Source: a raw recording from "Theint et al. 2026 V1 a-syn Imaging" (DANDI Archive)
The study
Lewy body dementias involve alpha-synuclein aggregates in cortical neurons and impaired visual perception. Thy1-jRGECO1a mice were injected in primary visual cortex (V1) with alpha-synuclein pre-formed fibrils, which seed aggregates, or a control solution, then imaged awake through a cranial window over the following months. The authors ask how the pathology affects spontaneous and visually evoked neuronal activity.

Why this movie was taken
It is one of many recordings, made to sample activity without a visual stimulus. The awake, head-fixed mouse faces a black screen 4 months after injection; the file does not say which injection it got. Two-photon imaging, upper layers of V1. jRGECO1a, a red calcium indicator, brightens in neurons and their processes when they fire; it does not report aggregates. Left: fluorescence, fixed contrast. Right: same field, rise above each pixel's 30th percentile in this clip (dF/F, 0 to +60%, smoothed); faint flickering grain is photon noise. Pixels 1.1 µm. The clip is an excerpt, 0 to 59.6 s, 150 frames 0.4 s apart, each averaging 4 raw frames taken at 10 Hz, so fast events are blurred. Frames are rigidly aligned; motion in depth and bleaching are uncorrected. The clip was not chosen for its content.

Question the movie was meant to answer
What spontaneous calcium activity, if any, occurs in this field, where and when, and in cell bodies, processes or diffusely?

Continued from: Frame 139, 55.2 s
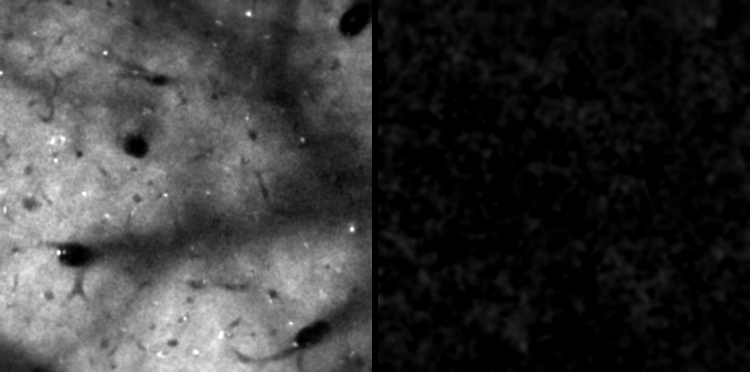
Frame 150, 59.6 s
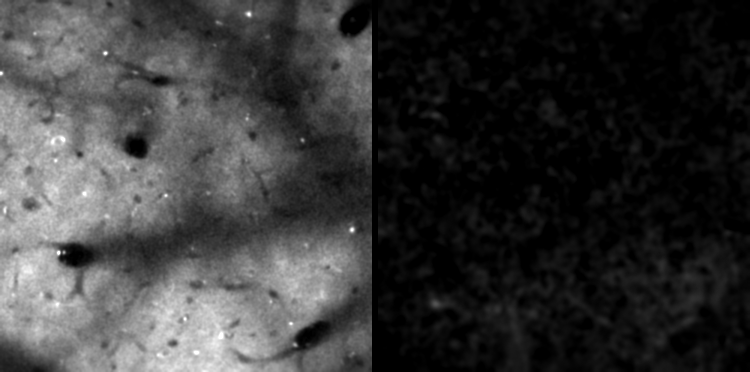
The neuropil falls to its lowest level of the minute and then rises once more. Dendrites and axons are below baseline almost everywhere at 56.0 s and reach about 4% below it at 56.4 s; at 56.8 s only the upper left recovers. The field averages about 5% above baseline at 58.4 s and 4% at 58.8 s, and by 59.6 s a weak rise lingers mainly toward the lower right. This fits ongoing shared input waxing and waning, with tilts that regional input or depth movement could cause. The small upper cell is weakly lit at 57.2 s. A compact spot left of the branched capillary at 59.6 s, about 6 µm across, could be a small cell or dendrite firing, seen only once. A short streak beside the curved capillary at upper left may be tissue displaced at the vessel edge.

Across the minute, sparse, brief and mostly asynchronous events recur in a handful of small cells, including ring-shaped somata, so some neurons here are probably firing. The neuropil shows repeated shared fluctuations of about 4-10%, and no wave can be followed. Slow drift in depth is real and clouds individual events. None of this can be linked to pathology, because the injection is unknown.

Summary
In upper V1, input and spikes let calcium into dendrites, axons and somata, where it brightens jRGECO1a until it is cleared. The imaged tissue is mostly neuropil, probably near the layer 1/2 border, with a few small rings that are probably somata whose nuclei exclude the indicator. A handful of cells brightened briefly, repeatedly and mostly out of step: a 14 µm ring at the vessel shadow's edge (2.4-4.0, 10.0-10.4, 12.4-12.8, 22.4, 34.8-35.6 and 53.6 s), a small upper cell (0.4, 18.0, 23.6, 42.0, 44.4, 47.6, 52.0 and 54.4 s, among others), a ring below the shadow (0.4, 15.6-16.4, 30.4 and 44.4 s), a ring below the round vessel (14.8, 38.8, 46.0 and 48.8-50.0 s), a ring to its left (12.0 s) and a site inside the right-hand shadow (54.8 s). Dendrites and axons rose together by about 4-10% at 10.0, 16.0, 18.0, 28.4, 44.0, 48.4, 54.4 and 58.4 s, most rises fading within about a second. No activation front crossed the field. The tissue also drifted slowly in depth, with a clearer change near 43 s.

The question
Spontaneous activity probably occurs at two scales. Cell bodies and similarly compact sites give sparse events, typically 15-50% above their surroundings and lasting about 0.4-1.6 s. The better ones rise within a frame or two and decay, show a ring-shaped soma or recur at one site, while bright specks beside the shadow-edge ring and the small upper cell stay steady. Diffuse neuropil rises are the commonest change, strongest at 44.0 s (about 10%) and 54.4 s (about 8%). Their size and rapid fall match rises of about 6% locked to the stimulus cycle in this mouse's grating recording, and capillary contrast does not follow them, so shared input is a sufficient explanation; tilted patterns, as at 6.4 s, may still include movement. One straight process, about 90 µm long, appeared near 18.0, 25.6, 35.2 and 48.0 s, with or without a neuropil rise, so it could carry its own calcium or be refocusing. With no electrical record or structural channel, no event is proven firing. Fast events are blurred, and with the injection unknown and one field sampled, this activity says nothing about pathology.

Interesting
Bright specks persist throughout, some on or within dark vessel profiles, and on average do not brighten with the neuropil. Lysosomal jRGECO1a, which accumulates and does not respond to calcium (PMC4846379, PMC6181368), would fit; vessel-associated ones could be autofluorescent perivascular macrophages, and lipofuscin is possible. I am sure they persist, unsure of identity. Emission spectra, indicator-free littermates and CD206 or LAMP1 staining would separate these.

The most active cells were nearly uncorrelated with each other. Each may be driven by its own inputs within a shared background, as neuropil correlations in V1 exceed those between cells (PMC5519560). Confidence in firing is moderate, strongest for the shadow-edge soma and the small upper cell. Fast volumetric imaging with a calcium-independent label would decide.

The shared rises recur irregularly. Arousal or locomotion could drive both neuropil and brain movement, so they may carry behavioural information. This is a guess. Pupil and running records, aligned with a structural channel, would test it.

